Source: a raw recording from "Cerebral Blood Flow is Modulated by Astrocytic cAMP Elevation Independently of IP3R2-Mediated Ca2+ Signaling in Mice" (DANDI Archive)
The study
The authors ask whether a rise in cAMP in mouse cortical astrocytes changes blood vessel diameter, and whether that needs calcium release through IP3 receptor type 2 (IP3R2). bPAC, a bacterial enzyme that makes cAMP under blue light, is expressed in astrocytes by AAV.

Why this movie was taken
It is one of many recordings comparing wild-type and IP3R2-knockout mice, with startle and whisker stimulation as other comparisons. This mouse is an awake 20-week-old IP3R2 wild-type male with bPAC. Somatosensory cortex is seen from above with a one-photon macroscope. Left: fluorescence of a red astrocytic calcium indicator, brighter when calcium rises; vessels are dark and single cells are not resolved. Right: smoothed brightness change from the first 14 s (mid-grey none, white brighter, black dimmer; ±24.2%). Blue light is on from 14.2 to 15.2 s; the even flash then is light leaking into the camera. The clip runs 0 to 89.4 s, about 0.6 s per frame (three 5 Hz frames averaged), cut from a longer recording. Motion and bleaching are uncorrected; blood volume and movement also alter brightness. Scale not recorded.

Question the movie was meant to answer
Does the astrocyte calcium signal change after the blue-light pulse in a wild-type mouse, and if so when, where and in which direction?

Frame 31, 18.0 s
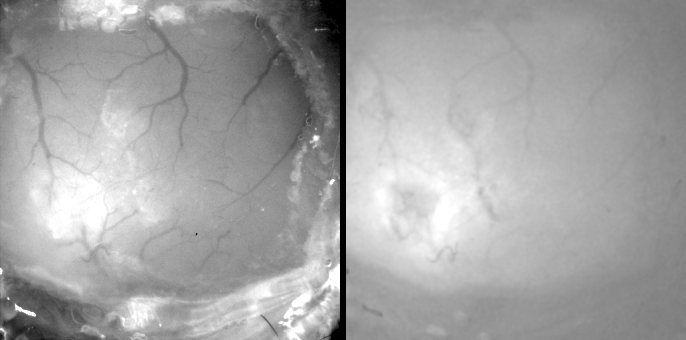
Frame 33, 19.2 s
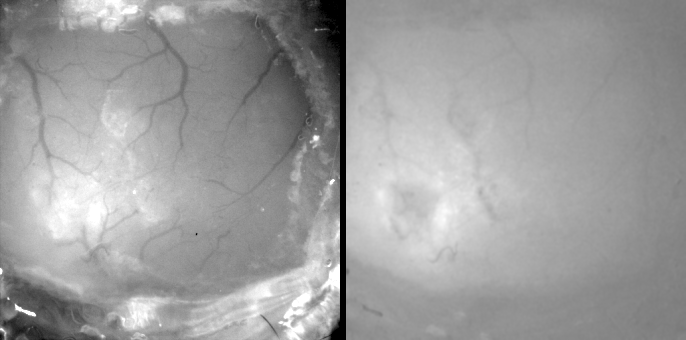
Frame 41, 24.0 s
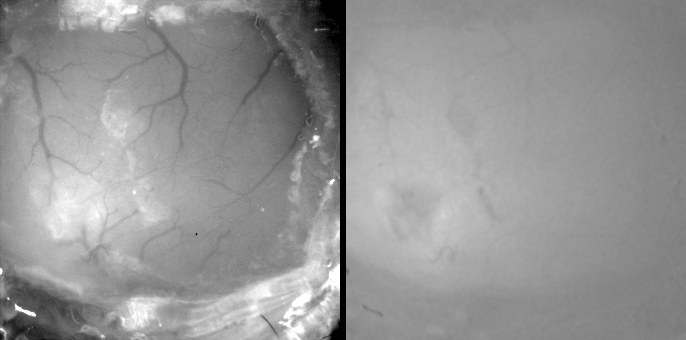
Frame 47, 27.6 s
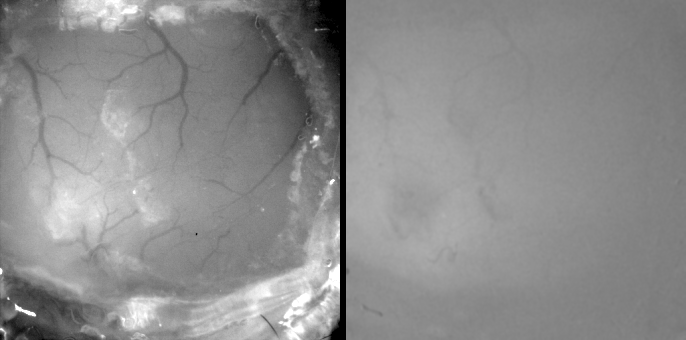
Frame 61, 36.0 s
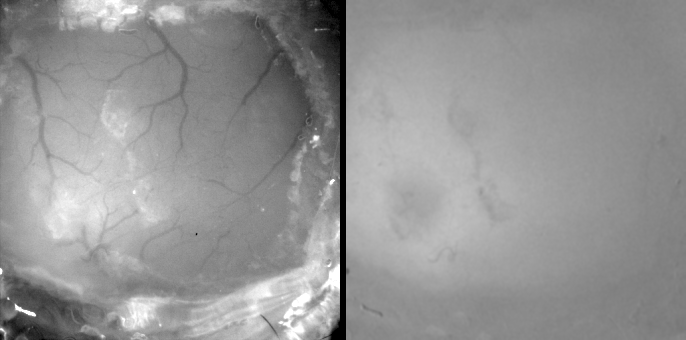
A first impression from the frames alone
The two spots that stay brightest after the pulse appear to become the darkest parts of the later ring. Seen: at 18.0-20.4 s two compact flanks of the core hold the strongest remaining rise. At about 58-64 s the darkest lobes of the ring lie at nearly the same positions, one on each side of the core. Inference: the undershoot may be a local debt, with the astrocytes that released most falling furthest below baseline about 40 s later, as store depletion or overshooting clearance would predict. It would also offer a rival to an expanding ring: two fixed sites with a large biphasic response around a diluted centre. Light-dependent bleaching or a lasting photochemical change of the most calcium-bound indicator is a serious alternative.

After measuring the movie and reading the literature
Brightest astrocyte spots later become the darkest
In one recording from one mouse, the two small patches of cortex whose astrocyte calcium signal stayed brightest after a blue-light pulse became, about 40 seconds later, the places that fell furthest below their starting level; the cause was not tested.

The tests that would decide the cause are missing: a pulse without bPAC, a trial without a pulse, a calcium-insensitive red reference and the full recording. The finding is clear in 1 of 5 bPAC movies and repeats cleanly in 0 of the other 4.

In this movie the first reader saw correctly. Two flanks of the pale core held the strongest signal at 18-21 s, and the lowest points at 58-65 s lie 2-3 pixels away (-3.7% and -3.1%). Early gain and deficit correlate at -0.73 around the core, but that figure is inflated by shared baseline frames; using separate quiet frames it is -0.54. A placebo comparison before the pulse already gives -0.38, with 29% of the slope, so part of the pattern was present beforehand. Using gain at 22-24 s the relation is weak (-0.19), and a shallower ring exists outside the flanks. Motion is 0.1 px or less. Averaging cannot reverse the sign at chosen sites, although projection may dilute the core, and the excerpt begins on a decaying event.

In the same mouse's other recording the hot flanks recur (map r=0.96) and fall low, but motion leaves a weak relation (-0.28 to -0.42), or +0.19 without correction. The other two wild types and the knockout give 0.04, -0.47 and +0.46; their local gains vary too little for a strong test.

Local sensitivity alone does not explain the pattern (partial r=-0.68 after other events). Simple bleaching fits the left flank badly, since its excess returns to near baseline, but could explain the right flank's remaining -0.7%. Large-vessel contrast is unchanged at 58-62 s; capillaries were not measured. Real local undershoot is my best reading, at about 40%.

Store depletion is not shown. The strong-response region gave relatively smaller spontaneous events at 66 and 72 s here and at 59 s in the other recording (region/far 0.61, 0.80, 0.69, against 1.10-1.20 before), 3 of 3 events in one mouse. Yet at 36 s the ratio was raised to 1.50, and at 66 s the flanks were no more suppressed than nearby tissue. Brightness from vessels and skull also changes in these events.

The source paper could not be read. The nearest opened paper ties resting astrocyte calcium to transient size; what is left as new is the site-matched reversal in one recording.

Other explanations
1. Bleaching or lasting photochemical change of the most calcium-bound indicator, about 25%. For: the right flank keeps about -0.7% to the end; the coarse relation occurs in the knockout; mRuby-based red indicators bleach under blue light. Against: the left flank recovers to baseline; between the two recordings (order assumed) baseline loss was not larger at the flanks (-12.9, -14.5%; core -14.8%).

2. Trend already present before the pulse (decay after the 0 s event, raised F0), about 15% as the main cause. For: the placebo has the same sign and 29% of the slope. Against: the quiet-baseline split still gives -0.54, and the flank excess turns back after 55 s instead of continuing.

3. Blood volume, about 10%. Against: large-vessel/tissue contrast at 58-62 s is at baseline (0.9438-0.9445; before 0.944-0.945). For: contrast was slightly higher at 71 s (0.9468); this ratio was not validated on a known dilation, and capillary volume was not measured.

4. Shared sensitivity or dilution, about 10%, contributing to the pale core. Against: partial r=-0.68.

5. Motion or clipping in this movie: rejected.

Photoswitching of the unnamed red indicator could feed the first seconds of gain but would not itself give a dip 40 s later.

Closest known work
Nearest opened: PMC7068654 (passages): resting calcium in astrocytes inversely predicts local transient amplitude, in slices and cortex in vivo. Same: local pairing of level and amplitude. Differs: level before a transient, not a deficit after it. Left as new: in one recording, the sites of greatest early response coincide with those of greatest later deficit.

PMC12440239 (passages): optogenetic astrocyte stimulation; cites modelled falls in spiking, possibly from ER depletion. No site-matched dip found by the terms searched.

PMC7875401 (keywords): ChR2 astrocyte model; no undershoot passage found.

PMC10487464 (passages): optogenetic Gq in astrocytes under a similar macroscope; no undershoot passage found.

PMC6981284 (keywords): astrocyte calcium and cAMP in behaving mice; no undershoot passage found.

PMC4846379 (passages): blue-light photoswitching and bleaching of red indicators; basis of the optical rival.

PMC5290324 (abstract only): light alone dilates vessels in naive mice.

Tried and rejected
Clipping and motion: rejected for this movie. Baseline brightness: controlled. Shared baseline: lowers r to about -0.55. Pre-pulse placebo: not clean (r=-0.38, 29% of slope), so the relation is partly pre-existing. Purely two-spot account: rejected, a weaker ring exists elsewhere. Ring expansion after 57 s: little change of radius. Flank-specific bleaching between recordings: no sign, order assumed. Flank-specific suppression at 66 s: not found, suppression is regional. Gain at 22-24 s: weak relation. Startle movie: uninformative (sd 0.2%, registration 0.89). Late maps of rec_16130079 after about 67 s (shift 10-20 px): discarded.

Processing: one-photon projection mixes depths and can blur or dilute, which may make the pale core; averaging three frames and fixed smoothing act on all times alike and cannot by themselves reverse the sign at the same sites. The excerpt matters: it starts on a decaying event that raises the 14 s baseline, and ends before recovery at the right flank is known.

